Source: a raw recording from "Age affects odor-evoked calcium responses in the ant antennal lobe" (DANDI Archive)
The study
The authors image calcium in the antennal lobe of living clonal raider ants (Ooceraea biroi) during odour stimulation, and ask whether odour coding differs between young (about two weeks) and older (about two months) adults. Stimuli are five general odorants, two alarm pheromones, or paraffin oil solvent.

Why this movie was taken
It is one of many recordings in the collection, not chosen for what it shows. An 18-day-old worker is given 48% ethylpyrazine, a general odorant, triggered from 2.4 to 7.4 s; the same ant has another recording with this odour. GCaMP6s reports calcium in Orco-positive olfactory sensory axons in the glomeruli. Two-photon, right antennal lobe; up is lateral, right is anterior. Top row: mean of 4 planes 25-70 µm deep; bottom row: 4 planes 85-130 µm deep. Left: fluorescence. Right: dF/F against the first 3 volumes (dark grey no change, brighter a rise, black a fall). 40 volumes, 1.21 s apart, 0 to 47.18 s; 0.385 µm per pixel. Only 8 of 33 planes are used, so some glomeruli are missed. Aligned in x and y only: depth shifts can cause flicker or mottling, and bleaching slow dimming; neither is corrected.

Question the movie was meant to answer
Does calcium in the glomeruli change around the odour stimulus and, if so, where, when and for how long?

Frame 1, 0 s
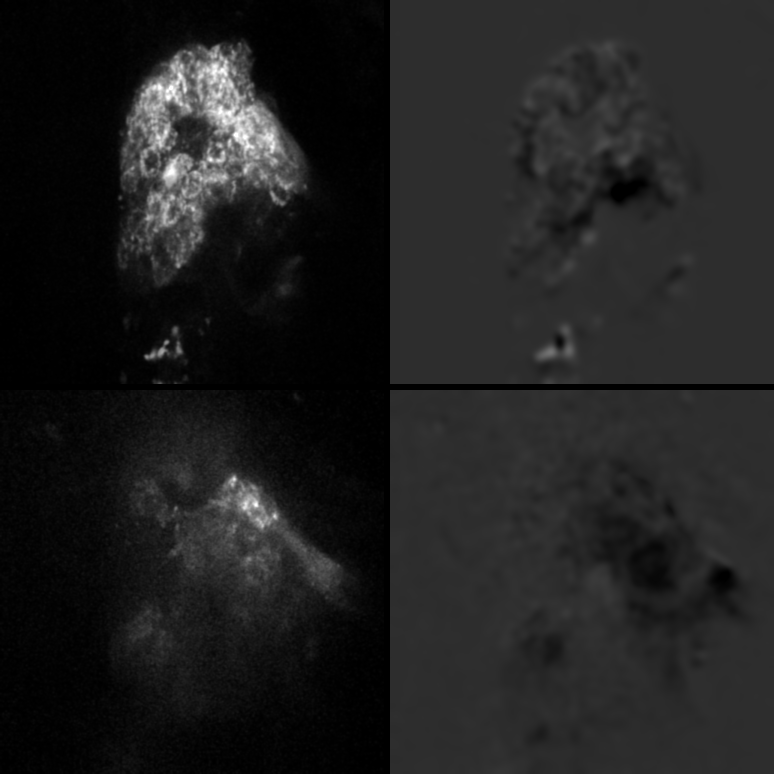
The axons of olfactory sensory neurons, whose cell bodies sit in the antenna, converge here on the antennal lobe and end in glomeruli, where they synapse onto projection neurons and local interneurons. In insects generally, neurons expressing the same odorant receptor, paired with the co-receptor Orco, share a glomerulus. An odour therefore becomes a pattern of active glomeruli. When receptors open, spikes reach the terminals and calcium enters through voltage-gated channels; GCaMP6s reports that entry, rising within a fraction of a second and decaying more slowly. The experiment asks which terminals ethylpyrazine recruits in this young adult, and for how long.

No odour has been given yet, so this is resting state. In the superficial planes, Orco-positive terminals form tightly packed rings, outlining many small glomeruli around an unlabelled gap. Deeper, a labelled tract at the anterior side, probably sensory axons entering from the antennal nerve, leads to fainter glomeruli, dimmed partly by light scattering in tissue. GCaMP6s in the anterior-medial superficial edge, some deep glomeruli and the tract reads below the three-volume baseline. That could mean calcium is higher in the next two volumes, the third of which coincides with odour onset, but a small depth shift is equally possible, so I would not call it inhibition.

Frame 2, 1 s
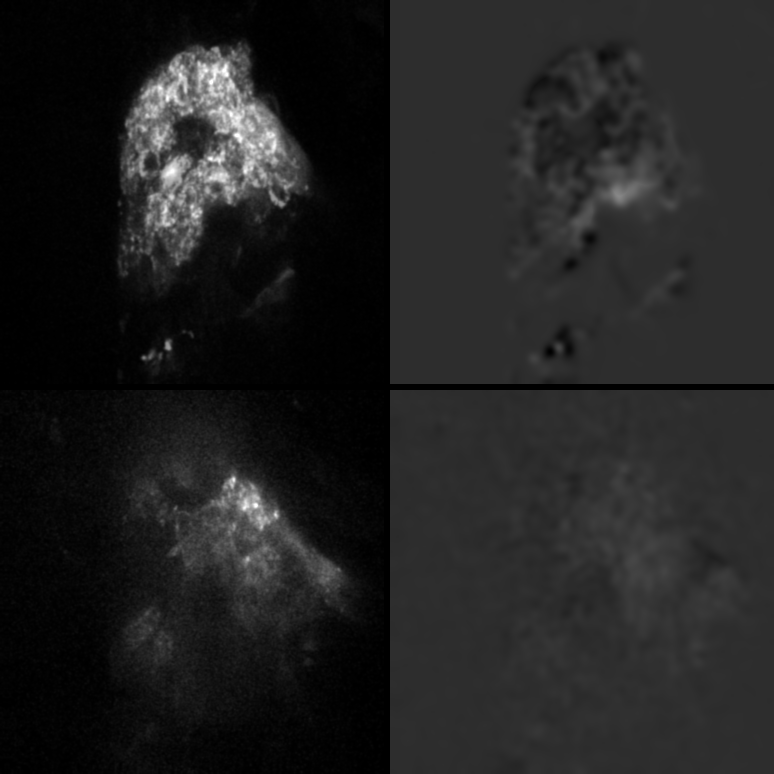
The ant has still not been given odour, so this interval shows the resting lobe, and the tissue itself has most likely moved. GCaMP6s at the anterior-medial superficial edge swings from well below baseline to above it, while the deep glomeruli and tract return close to baseline. Calcium entry alone would brighten terminals in place. Here the anatomy changes too: glomerular rings along that edge look different, a thin strand near the anterior-medial side becomes clearer, and the deep medial-posterior glomeruli change outline. Neighbouring terminals also show paired gains and losses. That favours a shift in depth, perhaps from muscle contraction or haemolymph pumping, and makes my earlier suggestion of a genuine calcium difference less likely.

Spontaneous firing in sensory neurons could still contribute at the edge, but one volume cannot separate it from movement. Because this volume is itself part of the baseline, a later response there must exceed this swing and last.

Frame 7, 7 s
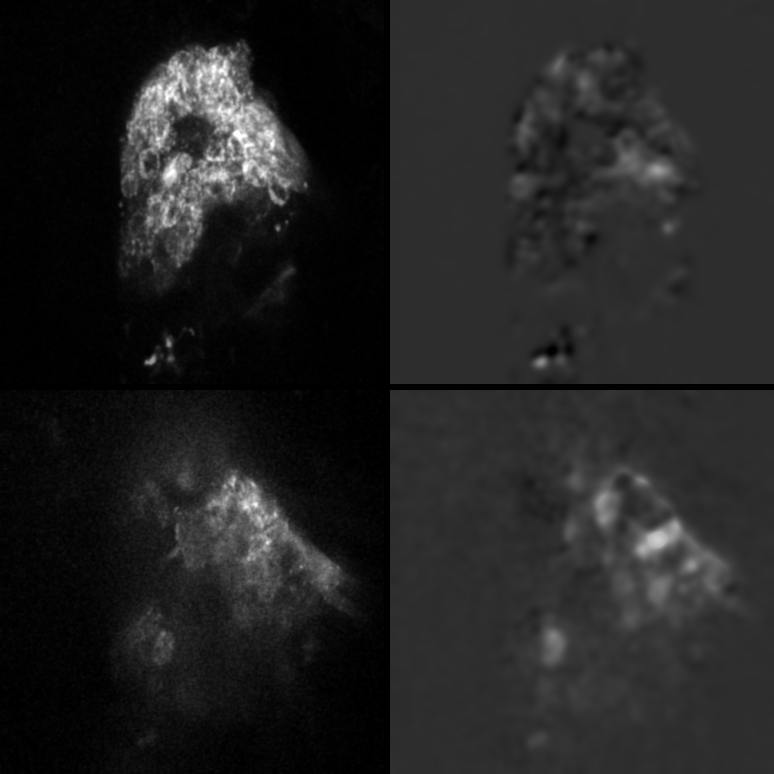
Ethylpyrazine probably begins to recruit a small set of deep glomeruli during the pulse, against a lobe that keeps moving. The strongest candidate is a deep glomerulus just inside the anterior tract. GCaMP6s there is about a third above baseline at 5 s, within a generally brighter deep lobe, so this is only a hint. At 6 s it stands alone at about 75%, while the end of the tract reads below baseline, and by 7 s the signal has roughly doubled over a larger area. Receptor-driven spiking that lets calcium accumulate in one receptor class's terminals would give such a local, growing rise. Its lag of about 2.5-3.5 s after the trigger could reflect odour delivery or slow build-up.

Other deep glomeruli, including a posterior-lateral and a medial-posterior one, brighten clearly only at 7 s. Their outlines also change, so depth shift could contribute.

The superficial anterior-medial terminals drop sharply at 4 s, then rise above baseline through 5-7 s. Most of that edge swings up and down between volumes, which favours movement over inhibition followed by excitation. One spot over the deep candidate instead climbs steadily, from about a third to a half above baseline, so it may belong to the response. Persistence after odour offset will test both.

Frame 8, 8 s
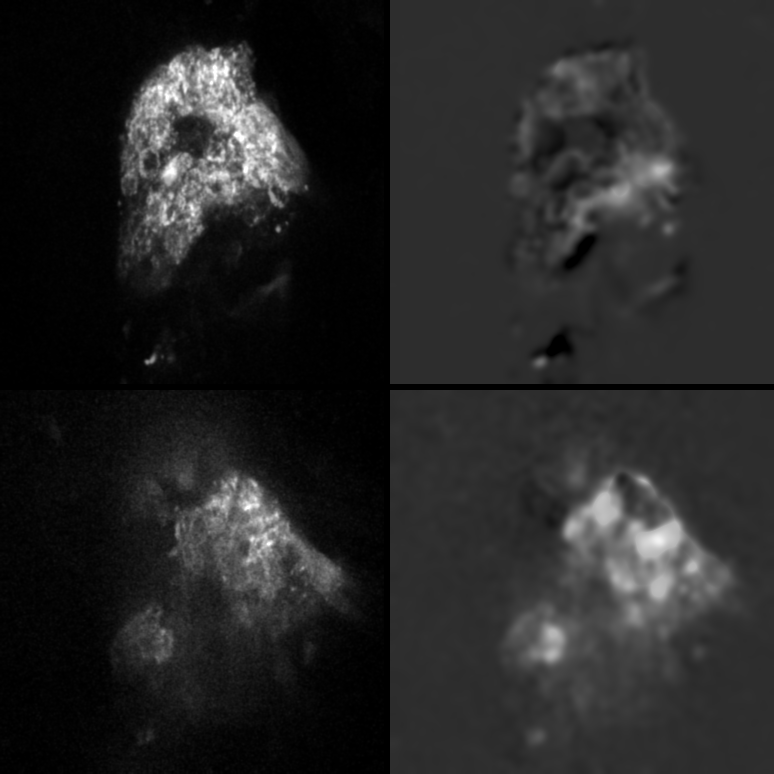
The response to ethylpyrazine now probably involves several deep glomeruli, and it is still growing about a second after the trigger ended. The deep glomerulus just inside the anterior tract strengthens in place, to nearly three times its resting signal. Patches already faintly active at 7 s, on the posterior side of the anterior group and medial to the candidate, also brighten within similar borders. The anterior-lateral glomeruli between them stay near baseline. This patchiness fits several receptor classes responding, each to its own degree. The late rise could reflect odour lingering at the antenna, continued firing or calcium accumulating in the terminals.

The tissue is still moving: superficial terminals along the posterior part of the medial border fall sharply beside ones that rise, and the deep medial-posterior glomerulus now appears as part of a broader cluster. Movement does not account for everything, because the deep rises are several times larger than the swings of up to about a fifth seen there before odour. The cluster has nearly doubled in signal, though its changing outline makes it less certain than the candidate. The superficial spot over the candidate also grows, to about two thirds above baseline, while the edge around it is no higher than before. A slow, in-place decay would best support the deep response.

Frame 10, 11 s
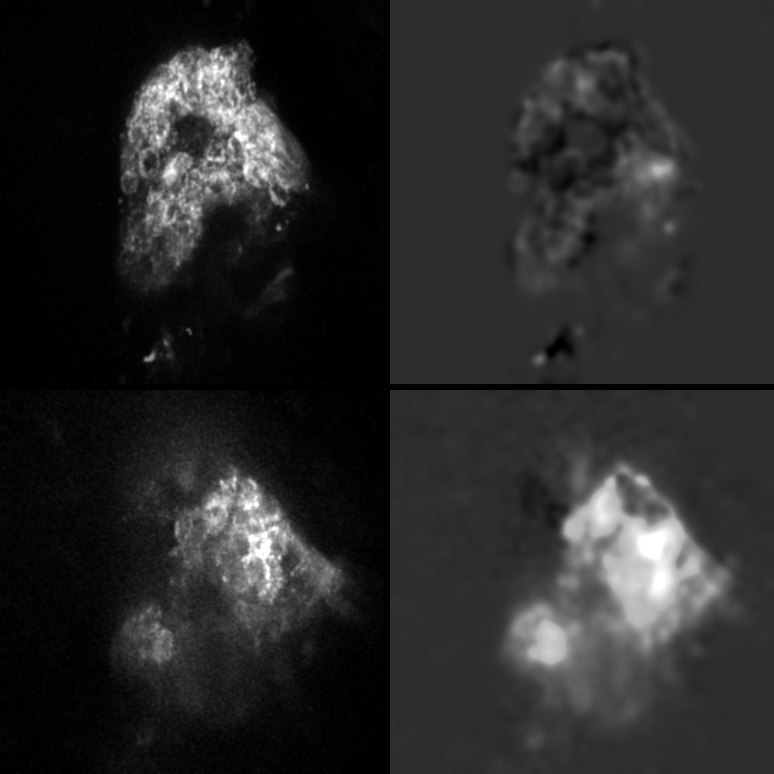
The deep response to ethylpyrazine is still strengthening 3-4 s after the trigger ended. Its persistence now makes sensory-neuron activity the best explanation. GCaMP6s decay alone could not produce a continuing rise, so calcium is probably still entering the terminals, perhaps because odour lingers at the antenna or the receptor neurons keep firing. GCaMP6s brightens first in the candidate just inside the anterior tract and in patches medial to it, then across the area between them. Scattered light may blur these neighbours together, so the merged area does not give a glomerulus count. The anterior-lateral glomeruli remain near baseline, so recruitment is still selective.

The medial-posterior cluster also brightens with a steadier outline, mainly on its anterior side, so I trust it more than before. Meanwhile, much of the superficial anterior-medial rise and the neighbouring fall fade, which fits movement reversing. One superficial spot directly over the deep candidate persists and may be the same response reaching upward. Some depth drift remains possible, as deep anatomy still changes slightly.

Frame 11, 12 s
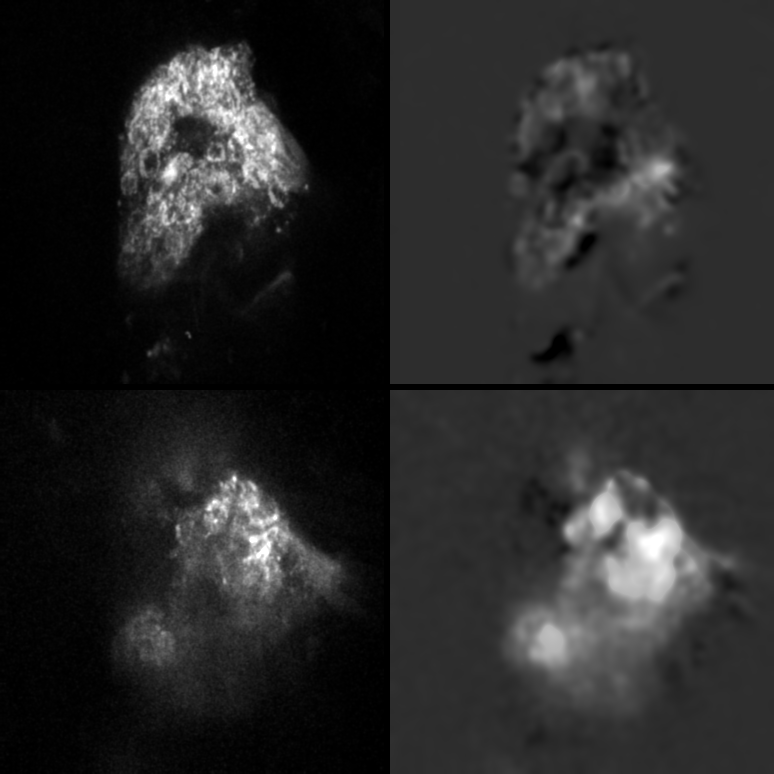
The ethylpyrazine response is still strong about 5 s after the trigger ended, and the dip in this volume is more likely tissue moving in depth than sensory neurons falling silent. GCaMP6s weakens in the medial part of the main deep response, whose second, more medial peak fades and whose medial edge retreats, while the lateral peak stays strong. The separate medial-posterior cluster dims too, although its anterior glomerulus remains well above baseline in the same place. In the same step the end of the anterior tract falls from clearly above baseline to slightly below it. The posterior-lateral patch, by contrast, holds its level.

Falling sensory-neuron firing at some sites cannot be excluded, but the rest of the lobe shifts as well: superficial glomerular rings come into view around the unlabelled gap, the medial strand sharpens, and gains along the medial border sit beside sharp losses. The superficial spot over the deep candidate keeps its signal while the rise spreads along that shifting border. I would therefore not time the peak from this volume; the persistent selective pattern is firmer than the dip.

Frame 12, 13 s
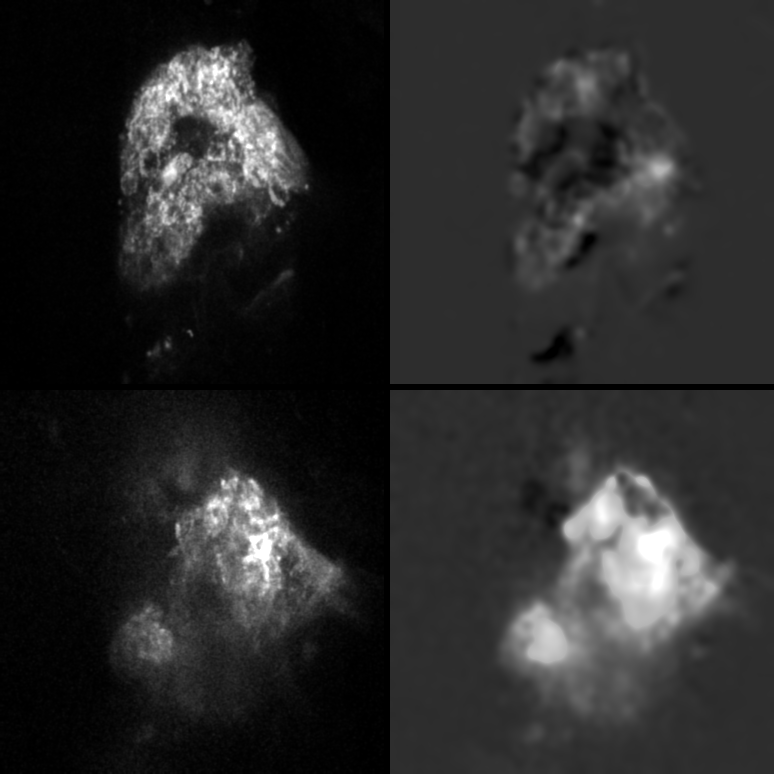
The ethylpyrazine response remains at full strength about 6 s after the trigger ended, as GCaMP6s recovers across the deep glomeruli to slightly above its level before the dip. The main deep response regains its medial edge and a second, more medial peak. The medial-posterior cluster brightens and fills out again, and the posterior-lateral patches strengthen. A dip and recovery at separate sites within about two seconds is more easily explained by tissue moving in depth than by several receptor classes pausing and resuming together. The tract supports this, because its anterior end goes from below baseline to above it as its outline changes, although calcium in active axons could contribute.

Anterior-lateral glomeruli beside the strongest response stay near baseline, so recruitment remains selective. Superficially, the spot over the deep candidate persists while the rise along the medial border weakens, consistent with a stable local response beside a moving edge. Sustained sensory firing, perhaps from lingering odour, remains likely.

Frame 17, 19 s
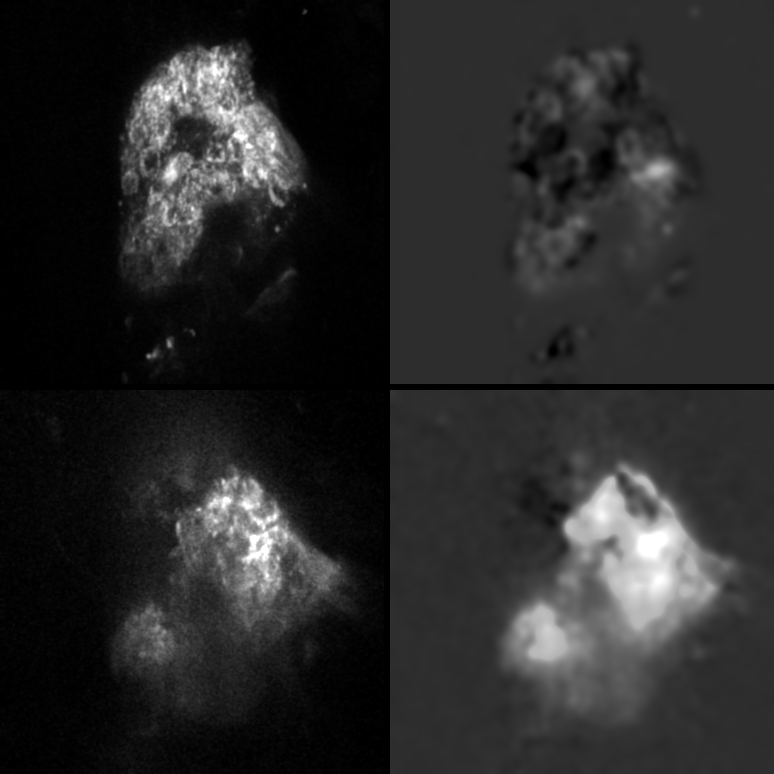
The ethylpyrazine response has become a plateau, still strong about 12 s after the trigger ended. That outlasts the decay expected of GCaMP6s alone, so calcium probably stays high in these terminals because lingering odour keeps the receptor neurons firing, or because they clear calcium slowly. The main deep group, the posterior-lateral patch and the medial-posterior cluster all keep their places, while the anterior-lateral glomeruli between them stay low.

GCaMP6s dips at 17 s in all of these sites together with the tract, so most of that step is movement. The strongest deep glomerulus has largely recovered by 19 s, at about four times its resting signal, so it shows no clear decline. The medial-posterior cluster does not recover fully, which could be a first sign of fading there or a difference in depth.

Superficial terminals along the medial border drop sharply at 15-16 s and largely recover by 17 s as the rings there change, so the tissue has moved again. The deep pattern survives that movement, which strengthens the case for genuine activity. The superficial spot over the deep candidate also stays roughly half to three quarters above baseline throughout, beside terminals that fall by up to 40%, so it is probably active too.

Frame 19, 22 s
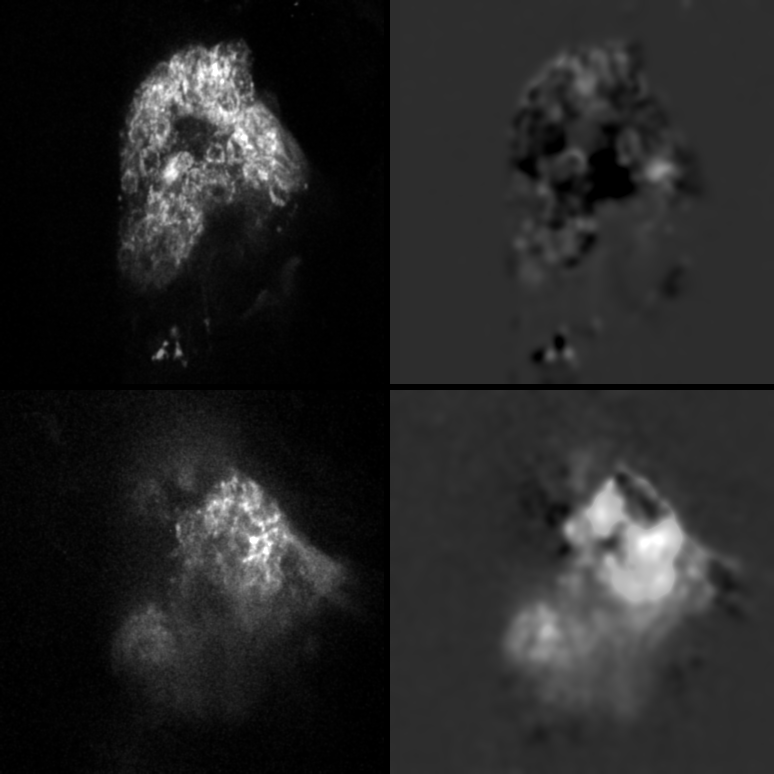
The deep response to ethylpyrazine holds its plateau through 21 s, and the sudden loss at 22 s is probably mostly movement rather than sensory neurons falling silent. At 22 s GCaMP6s drops sharply in the medial-posterior cluster, and the main deep group loses its medial edge and more medial peak. The lateral peak just inside the tract weakens less, and the posterior-lateral patch narrows but stays bright.

This repeats the 12 s dip, which reversed within about a second. The same step takes the anterior tract from above baseline to below it as its outline changes, blurs the medial-posterior cluster, and produces a deep loss at the superficial medial border. Receptor classes with separate terminals would be unlikely to decline so abruptly together with these changes in anatomy.

The surviving sites remain well above baseline about 15 s after the trigger ended, so calcium there is still raised. A true decline could be hidden underneath; recovery at the medial sites would argue against it.

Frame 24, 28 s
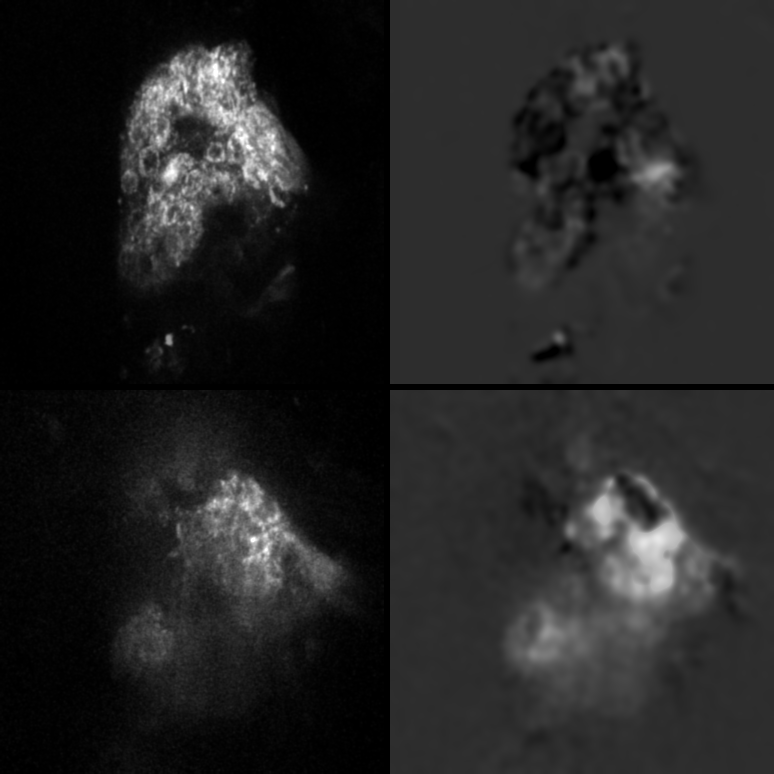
The response to ethylpyrazine is now subsiding slowly beneath the movement, though it is still clear about 20 s after the trigger ended. The medial sites partly recover at 24 and 27 s, and dip again at 25 and 28 s. The anterior tract swings up and down in the same volumes, so these fast reversals are mostly tissue moving in depth.

The tract is almost equally low at 22 and 28 s, which makes a fair comparison: between them GCaMP6s falls by about a quarter to a third in the main deep group, the posterior-lateral patch and the medial-posterior cluster alike. The 27 s recovery also falls short of 24 s in that cluster. Falling sensory-neuron firing, with terminals gradually clearing calcium, would explain a loss shared by all active sites, although bleaching or slow depth drift could contribute.

The lateral peak inside the tract remains strongest and the superficial spot above it persists. The anterior-lateral glomeruli, close to baseline during the plateau, have begun to sink below it, so they are losing signal of their own as well as staying outside the response. Bleaching, slow drift or a real fall in their resting calcium could do this.

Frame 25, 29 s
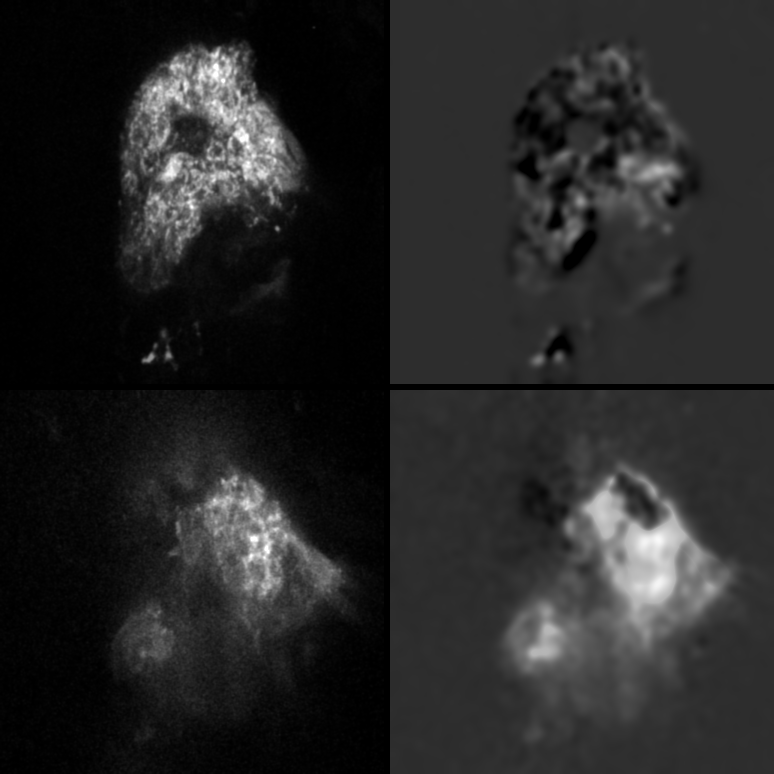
The terminals recruited by ethylpyrazine still hold raised calcium about 22 s after the trigger ended, and this interval's rebound is probably mostly tissue returning in depth rather than renewed sensory firing. GCaMP6s recovers together in the main deep group, which regains its more medial peak, and in the anterior side of the medial-posterior cluster, with little change in the posterior-lateral patch. The tract's anterior end swings from below baseline to above it in the same step, and its outline and the deep glomerular texture sharpen. Superficial terminals change too, with gains beside a sharp loss along the medial border.

The rebound is incomplete, which supports a slow fade. The tract is about as high now as at 18-21 s, yet the rise is about a quarter smaller in the lateral peak, about a third smaller in the medial part and the posterior-lateral patch, and about two fifths smaller in the medial-posterior cluster. Much of the weakness at 28 s was positional, but not all of it. A loss at every active site over eight seconds fits sensory firing that is running down, or calcium being cleared slowly, rather than a single movement. The anterior-lateral glomeruli do not take part in the rebound, so the sites that brighten are still the ones that responded.

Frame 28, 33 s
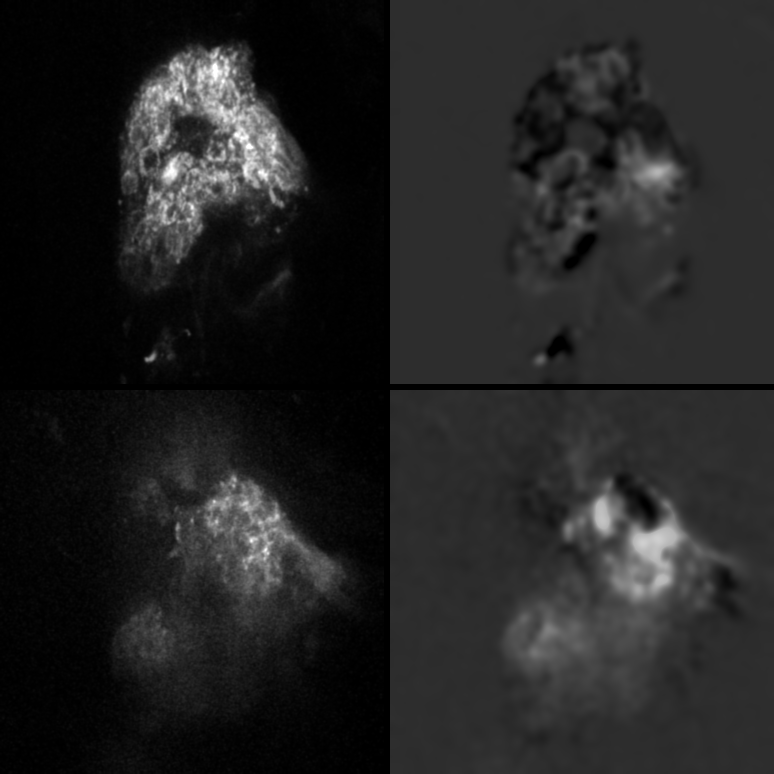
The terminals recruited by ethylpyrazine still hold raised calcium about 25 s after the trigger ended while the response continues to fade, and the sharp drop at 33 s is mostly another depth shift. From 29 to 31 s the anterior tract stays above baseline but declines, so those volumes are not fully matched in depth. Over them GCaMP6s falls by about a fifth in the lateral peak, the posterior-lateral patch and the more medial part of the main group, and somewhat less in the medial-posterior cluster.

At 33 s, GCaMP6s falls abruptly in the medial part of the main group and in the medial-posterior cluster, just as the tract's end drops below baseline and the deep texture blurs. A true loss lies underneath: at 25 s the tract was even lower, yet every deep site was brighter then. Sensory firing that is running down, with calcium being cleared, would explain it. The lateral peak, still at more than twice its resting signal, and a narrowed posterior-lateral patch persist, as in earlier dips.

The superficial spot above the deep candidate keeps its signal and spreads slightly, so that part of the response is not lost with the deep drop. The anterior-lateral glomeruli sink further below baseline.

